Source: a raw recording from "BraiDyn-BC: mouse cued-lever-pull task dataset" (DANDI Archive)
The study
A shared dataset in which 25 mice learned, over 15 sessions, to pull a lever with the right forelimb within 1 s of a tone and hold it for water, during wide-field cortical imaging. It was collected to relate cortex-wide activity to movement and behavioural change.

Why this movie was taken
One recording of many, not chosen for its content. Awake, head-fixed female VG1-GC#53 (VGluT1-Cre::Ai162, 129 days), training day 15. GCaMP6s in excitatory neurons reports population calcium through intact skull. Olfactory bulbs top, visual cortex bottom, left hemisphere left. Left panel: blue-excited fluorescence, fixed contrast. Right: blue minus violet dF/F, against each pixel's 25th percentile in the clip, -5.0% (black) to +18.5% (white); some vessel signal remains. Nine raw frames averaged per frame, about 0.3 s; 0-59.4 s of a longer session; spatial scale not recorded. Tones (0.2 s): 3.9, 32.8 s (successful pull; water 4.4, 33.3 s); 19.4, 26.0, 47.8, 54.1 s (pull too short, no water). Longer pulls: 4.2-7.8, 8.7-9.8, 13.4-14.9, 19.5-21.4, 26.2-27.2, 33.1-37.5, 41.2-42.6, 48.0-49.3, 54.2-55.4 s; licks accompany these. Motion-corrected; no bleaching correction.

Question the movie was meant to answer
Does activity across dorsal cortex change around tones, pulls, licks and water, and if so where and when?

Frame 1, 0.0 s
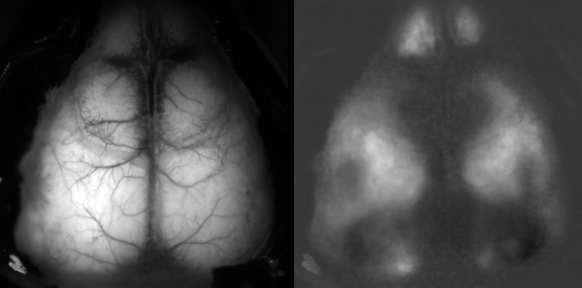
Through the intact skull we are seeing the summed calcium of excitatory neurons across both hemispheres. When VGluT1-lineage cells fire, calcium enters through voltage-gated channels and synaptic receptors and GCaMP6s brightens. Each pixel pools many cell bodies, dendrites and axons, weighted toward the upper layers, and the slow indicator stretches brief spiking to a second or so. Frontal motor areas, the somatosensory body map behind and lateral to them, midline retrosplenial cortex and posterior visual cortex are linked by long-range and callosal axons. The experiment asks how a well-trained mouse engages this network as it hears a tone, pulls with the right forelimb (controlled mainly by left sensorimotor cortex), licks and receives water.

Nearly four seconds before the first tone, and outside any listed pull, the cortex is already active. Roughly matching regions of both hemispheres, probably limb and trunk somatosensory cortex, stand about 10% above baseline, somewhat more strongly on the left. The olfactory bulbs are also raised, while medial frontal and retrosplenial cortex stay near baseline and right lateral visual cortex dips below it. Because baseline is each pixel's own lower quartile, such a dip marks one of its quieter moments, not proven inhibition. The load sensor reads only half its session average over these two seconds, so activity still decaying from an earlier movement is more likely than vigorous movement now; spontaneous fluctuation remains possible.

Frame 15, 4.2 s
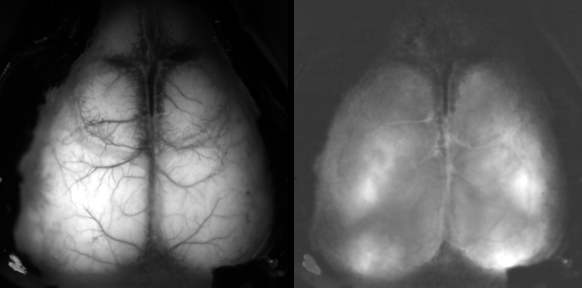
The cortex changes state before the tone, then rises almost everywhere as the pull begins. The earlier limb/trunk somatosensory and bulb activity falls by more than half within about 1.5 s, fitting a transient that was already ending. Right visual cortex rises from about 1.5 s, compact posterolateral patches of both hemispheres, probably whisker barrel cortex, follow by 1.8-2.1 s, and left visual cortex climbs later and less. Medial frontal motor areas join by 2.4-2.7 s. None of this can be a response to the 3.9 s tone, and the load sensor is low (0.3 of average) at 2-4 s, so gross body movement is unlikely; whisking, arousal or anticipation remain possible.

The sample that contains the tone, at 3.9 s, hardly differs from the one before. The broad jump across frontal, somatosensory and midline cortex appears at 4.2 s, with the pull and the first licks, so movement and its feedback explain it better than the sound, although a delayed tone response cannot be excluded. The response is bilateral rather than clearly stronger in the left hemisphere controlling the forelimb. Midline vessels flip from dark to bright, so blood probably adds to this broad rise; no in-plane brain shift remains. Water is not due until 4.4 s.

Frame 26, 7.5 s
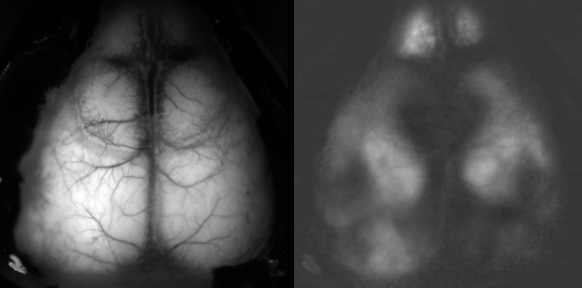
The cortex goes from a near-global rise to a regional pattern while the mouse holds the lever. By 4.8 s, just after water, excitatory activity peaks in both hemispheres, with its strongest focus moving from the posterolateral, probable barrel patches into limb somatosensory cortex. On the left that focus then drifts posteromedially by 6.0 s, perhaps from forelimb toward hindlimb and trunk territory.

Limb/trunk cortex stays active to 7.5 s, fitting continued proprioceptive and touch input from holding and bracing. A weaker anterolateral band also persists, plausibly mouth and licking-related cortex. Meanwhile medial frontal, retrosplenial and barrel populations fall back, and visual cortex declines, more completely on the right. The midline vessels fade too, so part of the earlier rise was probably blood or motion residue.

The olfactory bulbs brighten between 4.8 and 5.4 s and keep rising, perhaps through sniffing-driven mitral and tufted cells. Bulb and limb/trunk activity together resemble the opening pattern, so this combination is not unique to reward.

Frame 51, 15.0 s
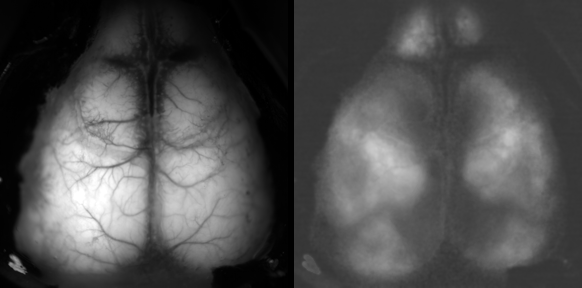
The cortex repeats its limb pattern twice without a tone or water, so neither is needed for it; movement and the accompanying licking, or arousal, fit better. Limb/trunk activity sinks after the lever is released, then climbs again in both hemispheres from 9.0 s, just after the short uncued pull begins, consistent with renewed touch and proprioceptive input. This pull recruits little beyond limb, lateral and bulb populations: medial frontal cortex stays near baseline and the midline vessels barely brighten, so the near-global onset rise is not obligatory.

Between pulls, at 11.4 s, most populations subside and right visual cortex drops well below baseline, a dip that may be partly hemodynamic. By 12.6 s, before the next pull, left probable barrel cortex, right visual cortex and, weakly, medial frontal cortex rise while limb patches stay low. This resembles the lead-in to the first pull, favouring whisking, arousal or movement preparation.

From 13.5 s, as that pull begins, nearly all cortex brightens again. The midline vessels flare at 13.8 s, probably from blood. By 15.0 s they have faded, while limb/trunk, lateral and visual activity persists. The bulbs, near baseline at 12.6 s, again rise later than the cortex.

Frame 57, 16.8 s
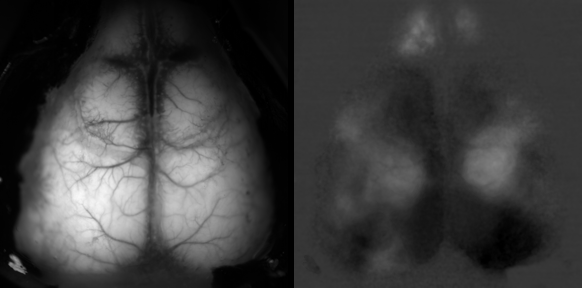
The cortex quiets after the lever is released, but in stages, so this is more than one shared calcium decay. Excitatory populations in posteromedial limb/trunk cortex, probably hindlimb and trunk territory, strengthen into compact patches by 15.6-15.9 s, after the 14.9 s release. GCaMP6s lag could explain some of this, but new sensory input from postural adjustment or the limb returning to rest is plausible. The left patch then fades first, leaving the right stronger at 16.8 s, again not the asymmetry expected from right-forelimb control alone.

Visual activity falls throughout, and the anterolateral, possibly mouth-related band collapses mainly after 16.2 s. By 16.8 s medial frontal, retrosplenial and especially right visual cortex lie below baseline. The right visual dip repeats the one at 11.4 s, suggesting a recurring between-pull state: reduced excitatory drive as movement or arousal wanes, perhaps exaggerated by delayed blood-volume changes. The bulbs dim only modestly, consistent with a drive such as sniffing that outlasts the pull.

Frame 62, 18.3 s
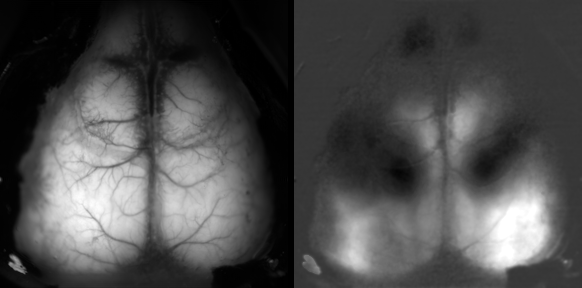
The cortex switches from a limb-dominated pattern to nearly its opposite, with no tone, logged pull or water. Limb/trunk somatosensory populations fade to near baseline by 17.4 s and then fall below it in both hemispheres, consistent with sensory drive ending after movement: the load sensor drops from about twice its average at 14-16 s to 0.3 at 16-18 s. Delayed blood changes may deepen the dip. The bulbs also fall below baseline by 18.0 s, perhaps as sniffing subsides.

Meanwhile retrosplenial and right visual populations rise by 17.4 s and medial frontal cortex follows. Left visual cortex activates laterally first, while its medial part stays low until 18.3 s, when posterior activity surges on both sides. This staggered order, with midline vessels remaining darker than the adjoining cortex, argues against a purely vascular or motion effect.

An internal state of the still mouse, a change in arousal, or visual input could be responsible for medial and posterior areas rising while somatomotor cortex falls. The tone is still 1.1 s away. The earlier right visual dip was therefore brief, not a feature of the whole between-pull state.

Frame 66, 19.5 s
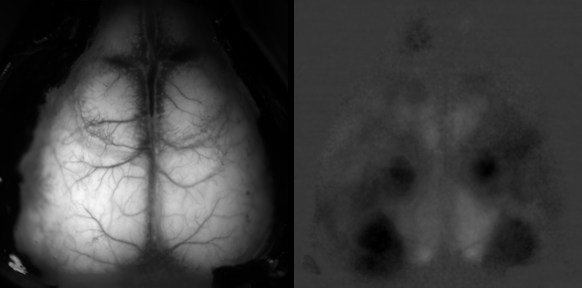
The medial and posterior coactivation ends before the tone, and the cortex enters this trial quiet. The surge is still filling left visual cortex at 18.6 s, but posterior activity then collapses within about 0.6 s, so loss of the tone-independent drive fits better than any response to the 19.4 s tone. On the right it falls from about 14% to 4% in a single 0.3 s step, faster than the 0.36-0.51 s half-decay of GCaMP6s in transgenic mouse visual cortex (PMC4177405), so a hemodynamic component probably sharpens the drop.

A discrete core in each visual cortex, probably primary visual cortex, falls below baseline by 19.2 s, while adjoining posteromedial populations stay slightly raised. Delayed blood volume could deepen these dips, but the left core, which surged less, sinks further, so a simple blood aftereffect proportional to activity is unlikely. Recruited inhibition is possible, though nothing here reports it. Medial frontal activity fades more gradually.

The limb/trunk dips shrink to compact spots, with the left recovering more by 19.5 s, and the bulb dip is lifting. No broad tone or pull response is visible yet, though GCaMP6s lag leaves little time for one. Unlike the first trial, this tone is not preceded by rising activity.

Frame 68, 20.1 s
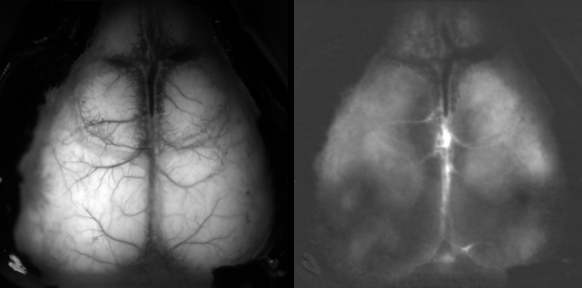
The tone and pull now recruit the quiet cortex within about 0.3 s. With no build-up beforehand, this onset is tied more clearly to the trial than the first one was, although tone and pull begin only 0.1 s apart and remain inseparable.

Lateral frontal and anterolateral somatosensory populations respond first in both hemispheres, with a compact focus in far-lateral right cortex, perhaps mouth, face or secondary somatosensory territory, by 19.8 s. Licking or facial movement could drive it. By 20.1 s this focus merges into a broad band. Limb/trunk cores, still low at 19.8 s, are now above baseline, fitting sensory feedback arriving after movement starts. The visual cores recover last, the right ahead of the left, while medial frontal and posteromedial cortex stay weak.

No water follows this pull, so the rise does not require reward. The bulbs brighten alongside the cortex this time, but the flaring midline vessels suggest that motion or blood residue adds to the abrupt jump.

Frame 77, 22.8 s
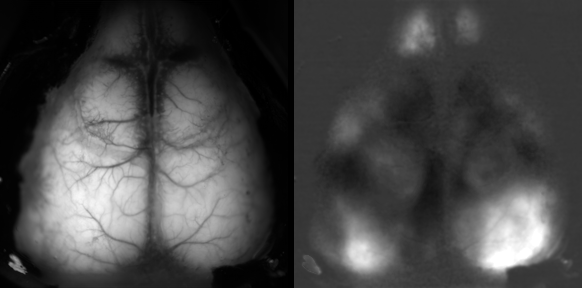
The cortex passes from movement-related activity to an intense visual surge after the failed trial. Right lateral frontal and far-lateral populations peak near 20.4 s. Limb/trunk cores then sharpen by 21.0 s and stay strong to 21.6 s, just after release, as the midline vessels fade; this order fits motor drive followed by sensory feedback. The left core outlasts the right at 22.2 s, reversing the previous pull's asymmetry, so neither side dominates consistently. The bulbs strengthen until about 22.2 s, again outlasting frontal activity.

Between 22.5 and 22.8 s, both visual cortices jump within a single sample, the right from baseline to about 18% over a much larger area, while medial frontal, left retrosplenial and left probable barrel cortex sit below baseline. Medial frontal cortex joined the earlier surge; here the visual rise starts without it. No tone, logged pull or water coincides, and the load sensor is low (0.3 of average), so gross movement is not the trigger. Visual input, eye movement or an internal state change could drive it. Its speed and discrete foci argue against blood alone, though blood may deepen the dips.

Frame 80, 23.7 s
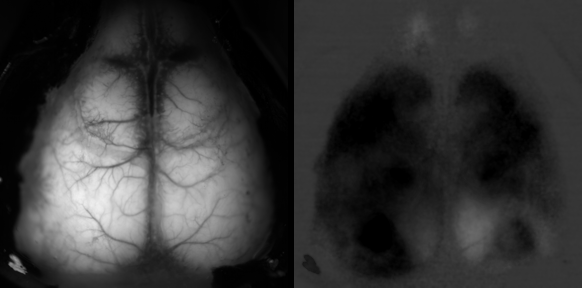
The visual surge collapses while its remaining activity shifts medially, and the cortex as a whole falls into a quiet state. By 23.1 s, as the visual cores weaken, posteromedial populations bordering retrosplenial cortex rise on both sides, more strongly on the right, while medial frontal cortex stays low. Spread through visual-to-retrosplenial connections is plausible, though a shared input with regional delays could look the same.

The left visual core drops below baseline first, then the right, leaving a posteromedial remnant at 23.7 s. This repeats the ending at 19.2 s, including the deeper dip on the less active left, suggesting a recurrent sequence of excitation followed by withdrawn drive or inhibition.

Frontal, lateral somatosensory and compact limb/trunk populations also sink, and the bulbs fade, with no logged event. The load sensor is already low (0.3 of average at 22-24 s, after 2.6 at 20-22 s), so lost movement-related drive fits this breadth, but delayed blood-volume changes probably exaggerate it.

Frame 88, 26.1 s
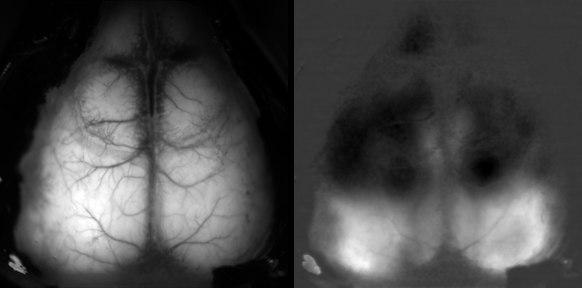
The cortex leaves its quiet state through two distinct activations. Between 24.3 and 24.6 s, medial frontal, retrosplenial and peri-visual populations rise together on both sides, while the visual cores, especially the right, lag and limb/trunk cortex stays well below baseline. This resembles the medial-posterior state at 17.4-18.3 s, including the bulbs falling, again with no tone or logged pull. The load sensor is at 0.2 of average, so it looks like a recurring internal state of the still animal. The visual cores fill in as the medial activity wanes by 25.5 s, then dim again at 25.8 s.

By 26.1 s, excitatory activity surges across both visual cortices and adjoining posterolateral, possibly barrel, areas, from near baseline to about 12%. The right posterolateral focus had been active at 25.5 s but was already weaker at 25.8 s, so the surge did not grow steadily from it. The jump falls in the sample spanning the 26.0 s tone and the 26.2 s pull, and could reflect either, although similar surges occurred without events. Unlike the previous trial, lateral frontal cortex does not lead. Both forelimb territories begin to recover equally; a right hindlimb/trunk spot remains darkest.

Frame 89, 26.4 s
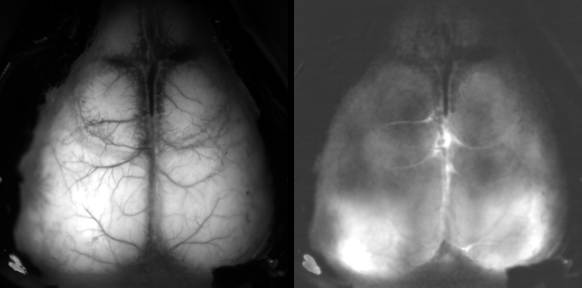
The tone and the start of the pull now engage the anterior cortex that had been suppressed. Within about 0.3 s, excitatory populations in frontal and somatosensory cortex of both hemispheres go from below baseline to modestly above it, with lateral frontal cortex somewhat stronger on the right. The right limb/trunk core rises too but remains the dimmest spot, again fitting sensory feedback that lags movement. A faint patch in left, possibly forelimb, somatosensory cortex is matched by a similar level on the right, so there is no lateralization.

Visual cortex climbs further on both sides, by about 4% on the left and 2% on the right, so the left now leads. The posterior surge began one sample before the anterior recruitment, so the two probably have partly different drivers.

The bulb dip lifts at the same moment, perhaps with renewed sniffing. The midline sinus and its tributary veins flare abruptly, so blood probably inflates the shared jump, as at earlier pull onsets.

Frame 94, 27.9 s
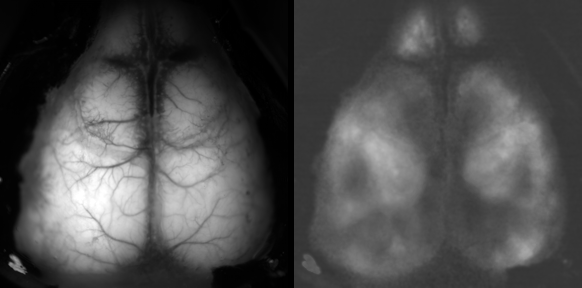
The cortex moves from the posterior surge into the movement-and-feedback sequence seen at earlier pulls. Left visual activity falls by about a third by 26.7 s and more than half by 27.0 s, a rate compatible with ordinary GCaMP6s decay. The right side outlasts it: its visual core holds near 12-14% until 27.3 s before fading, so the two hemispheres lose their visual drive at different times.

Frontal and lateral populations strengthen over the same interval, and by 27.0 s compact far-lateral foci appear in both hemispheres, strongest on the right at 27.3 s. Mouth or secondary somatosensory input from licking is plausible, as in the previous trial. As these foci weaken, limb/trunk populations sharpen through 27.9 s, past the 27.2 s release. Brief lever contacts at 27.6 and 27.9 s and high body load supply further touch and postural input, so this need not be indicator lag. Both sides participate, so right-limb use still produces no clear lateralization.

An adjoining lateral somatosensory zone, probably barrel cortex, stays comparatively inactive, especially on the left, so feedback does not engage the body map uniformly. The bulbs brighten from about 27.0 s, again trailing cortex, while medial frontal and retrosplenial activity subsides.

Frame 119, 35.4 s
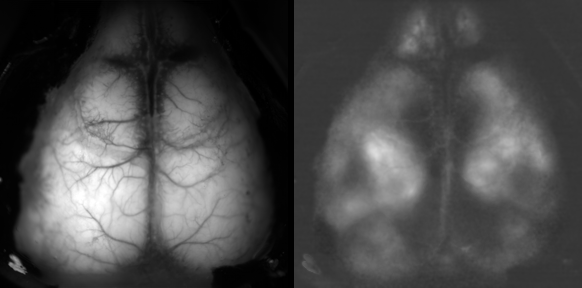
The cortex completes its post-pull sequence, resets, and enters the second rewarded trial. Limb/trunk populations remain strong at 29.1 s, over 1 s after the last brief lever contact at 27.9 s; the load sensor reads twice its average at 28-30 s, supporting continued postural movement. They fade by 30.3-30.6 s, the right outlasting the left, as the animal becomes still. By 31.8 s lateral frontal and probable barrel cortex are modestly active, while the bulbs and left visual core lie below baseline.

At 32.1 s, 0.7 s before the tone, frontal and retrosplenial populations jump on both sides, from about 2% to 6-10%, with left barrel cortex, while limb cores stay low. This frontal part fades by more than half by 32.7 s but retrosplenial activity persists, so arousal or preparation, not the sound, starts it. At 33.0 s, between tone and pull, most of cortex rises slightly.

By 33.6-33.9 s, after water, limb and visual cores are intense, though flaring midline vessels indicate blood residue. During the hold, visual activity fades, the bulbs recover late, and left limb activity begins to extend from a probable forelimb focus posteromedially. This left bias fits right-forelimb feedback, but hold duration and reward remain inseparable.

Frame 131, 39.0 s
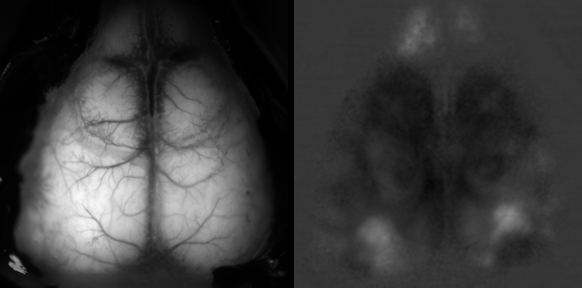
The cortex sustains its limb/trunk response until the end of the long hold, then shuts down rapidly. Through 36.6 s both limb/trunk populations stay active as the midline vessels fade, supporting continued touch and postural input. By 37.2 s, before the 37.5 s release, the right anterolateral limb focus, probably forelimb, strengthens and becomes dominant at 37.8 s. Because the vessels do not flare, local excitation is likely, perhaps from left-limb bracing or bilateral adjustment. The left bias I linked to right-forelimb feedback was therefore temporary, even within this pull.

Medial frontal cortex rises weakly around release, but by 39.0 s frontal, limb and retrosplenial populations lie below baseline. Lost sensory drive and falling arousal could contribute, with delayed blood changes deepening the dip. The bulbs dim more slowly, again outlasting cortex.

Visual cortex follows a separate course: left activity returns by 37.8 s, while the right core stays suppressed and a focus ignites at its anteromedial edge only by 39.0 s. This staggered, local activation argues against uniform cortical silencing.

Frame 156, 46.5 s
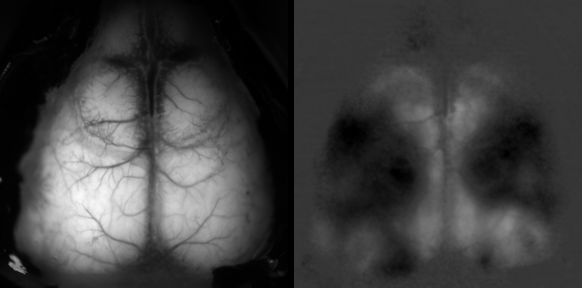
The cortex passes through the medial-posterior state twice, on either side of another uncued pull. By 40.2 s right visual activity has spread around a weaker core while limb/trunk dips deepen. At 40.5-40.8 s medial frontal and retrosplenial populations rise together to about 3% and 5-8% as both visual cores go dark, within a second of the 41.2 s pull; other such episodes preceded no pull, so it is not a specific preparation signal. Soon after the pull begins, most cortex rises with limb cores lagging, though flaring midline vessels inflate this.

At release, limb/trunk populations are strong, especially on the left, beside inactive probable barrel cortex. They stay high to 43.5 s, when the right becomes the brighter core, around a brief lever contact at 43.3 s and with the load sensor at 2.5 times average, so renewed movement rather than indicator lag sustains them. The bulbs stay active too.

By 45.3 s limb and bulb activity has collapsed, medial frontal and retrosplenial populations are active again, and both visual cores are deeply suppressed, the left more. The visual cores then recover, right ahead of left, while lateral somatomotor cortex sinks further. The load sensor is at 0.2-0.3, supporting a recurring internal state of the still mouse, and it begins well before the 47.8 s tone.

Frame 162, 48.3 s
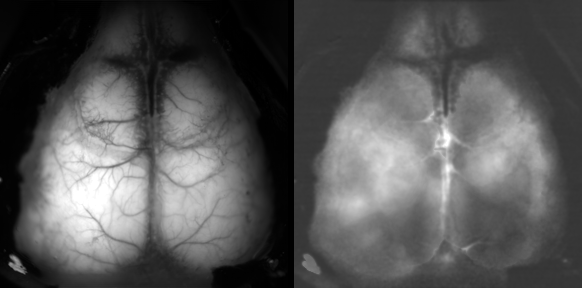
The cortex leaves the medial-posterior state before the tone, then recruits somatosensory populations as the pull starts. Visual activity peaks briefly at 46.8 s, strongest on the right, and as it collapses medial frontal activity peaks at 47.1 s. By 47.4 s that fades while lateral somatosensory cortex, chiefly on the left, recovers from its dip. This shift begins before the 47.8 s tone, so whisking, arousal or small unlogged movements are likelier causes.

Limb/trunk dips fill in at 47.7 s, in the sample that contains the tone but precedes the pull, and both regions are clearly active by 48.0 s, around pull onset. Because the midline vessels have not yet flared, this rise is probably neural. Limb cores therefore do not always lag: preparation, earlier bracing or the tone itself may engage them. The left response is broader and includes a posterolateral focus, probably barrel cortex, so right-forelimb control alone cannot explain the bias.

The bulbs start to brighten at 47.7 s together with the limb cortex rather than after it, perhaps through sniffing. At 48.3 s vessel flare inflates the wider rise, while visual cortex, especially right, stays comparatively weak.

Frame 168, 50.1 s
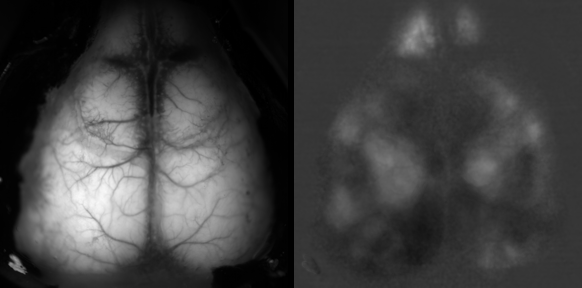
The cortex passes through peak limb feedback into a staged shutdown after this unrewarded pull. By 48.6 s limb/trunk populations are intense on both sides, with a stronger probable forelimb response on the left. They stay strong as the midline vessels fade through 48.9 s, supporting genuine excitation. The left bias fits right-forelimb input; passive forelimb displacement in other mice drives contralateral forelimb somatosensory cortex (PMC10097678). Unlike the longer rewarded holds, the left focus does not migrate posteromedially here: forelimb and hindlimb/trunk parts decline together until both are weak at 50.1 s.

After the 49.3 s release, medial frontal activity reaches baseline by 49.8 s and lateral frontal activity by 50.4 s, while compact limb and far-lateral, possibly mouth-related, foci fade in between. The bulbs strengthen until about 49.5-49.8 s and again outlast most cortex. Right visual cortex dips first, then partly recovers as left medial visual cortex sinks; this opposite timing argues against one shared blood effect.

The inactive left zone beside limb cortex may also be barrel cortex, in which case the posterolateral focus I called barrel could be its posterior edge or a neighbouring association area.

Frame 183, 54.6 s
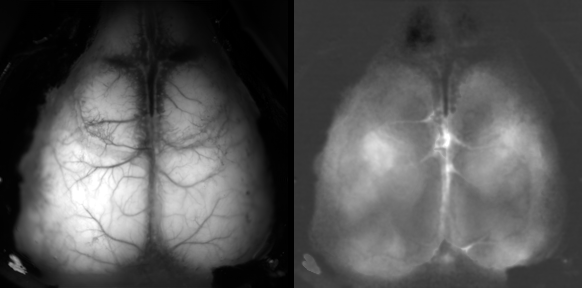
The cortex goes through another medial-posterior episode after the failed pull, then is recruited by the next trial. At 50.7 s, as limb/trunk and frontal populations sink toward baseline or below it, both visual cortices surge in one step from about -3% to 15%, the left more broadly, and are already halving by 51.0 s. The visual cores then plunge by 51.6 s as retrosplenial populations rise; medial frontal cortex follows by 52.5 s. The right visual cortex reignites alone from 51.9-52.2 s while somatomotor cortex reaches its deepest dip. The earlier order, with visual cores recovering after medial activity, therefore held only in part. One-sided reactivation argues against a purely shared drive; local or callosal dynamics are possible, and blood probably deepens the dips. The load sensor stays at 0.2 of average throughout, so gross movement does not cause these swings.

By 54.0 s, in the sample containing the tone, this state has largely dissolved and a faint left somatosensory patch has appeared, too early to attribute confidently to the tone. A left, probably forelimb, focus is distinct at 54.3 s, before the midline vessels flare, and strongest at 54.6 s, fitting right-limb use, though vessel flare inflates the wider rise. The bulbs remain suppressed, so their activation is not locked to pull onset.

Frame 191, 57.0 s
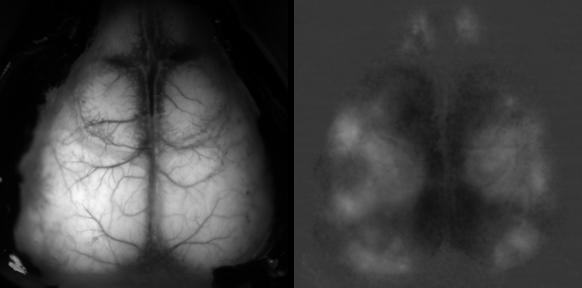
The cortex completes the pull-to-feedback sequence, then shuts down from the midline outward after this unrewarded trial. The left, probably forelimb, focus stays strongest through 55.8 s, after the midline vessels have faded, so this left bias is largely neural and fits right-forelimb input. Through 56.1-56.7 s, around a brief lever contact at 56.1 s, the forelimb and hindlimb/trunk parts fade together, with the forelimb part still ahead, so the focus does not migrate posteromedially. The earlier failed pulls at 19.5 and 26.2 s lacked this clear left bias, so it varies between trials.

After the 55.4 s release, frontal activity declines steadily, and by 57.0 s medial frontal and retrosplenial populations lie below baseline, perhaps deepened by delayed blood changes. The left probable barrel zone falls before its neighbours, leaving an anterolateral, possibly mouth-related focus brightest and a second focus behind it. This suggests persistent facial input, with drive lost locally, although no lick contact is recorded after 55.2 s. Visual cortex peaks around 55.5-55.8 s, then dims, its left core first.

The bulbs swing from suppressed at 54.9 s to active by 55.8 s, again later than cortex, and then fade with it, plausibly through resumed sniffing.

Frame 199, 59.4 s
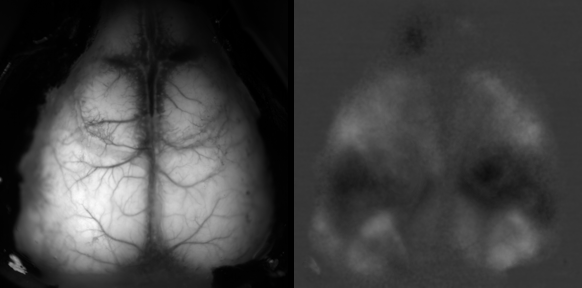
The shutdown I described at 57.0 s was premature: limb/trunk and anterolateral populations rebound in both hemispheres at 57.6-57.9 s, while the left barrel zone stays weak. The rebound coincides with a brief lever contact at 57.4 s, with no tone, water, lick contact or midline vessel flare, so a small forelimb or postural movement is the likeliest cause. The bulbs peak with it, consistent with sniffing accompanying such movement.

The real shutdown follows within 0.6 s. Medial frontal, retrosplenial and visual populations fall deepest by 58.5 s, the medial part of right visual cortex most, while left limb activity lingers.

By 59.1 s the pattern inverts: medial cortex returns to near baseline, the right limb and both barrel territories fall well below it while the left limb territory stops near it, and lateral frontal bands and discrete visual foci rise, the latter spreading by 59.4 s. The left bulb falls below baseline. Unlike the medial-posterior episodes, lateral rather than medial frontal cortex leads, and the load sensor is near its average, not low, so low limb and bulb activity can accompany different states. Blood may deepen these dips, but their opposing directions favour a reorganization of neural activity.

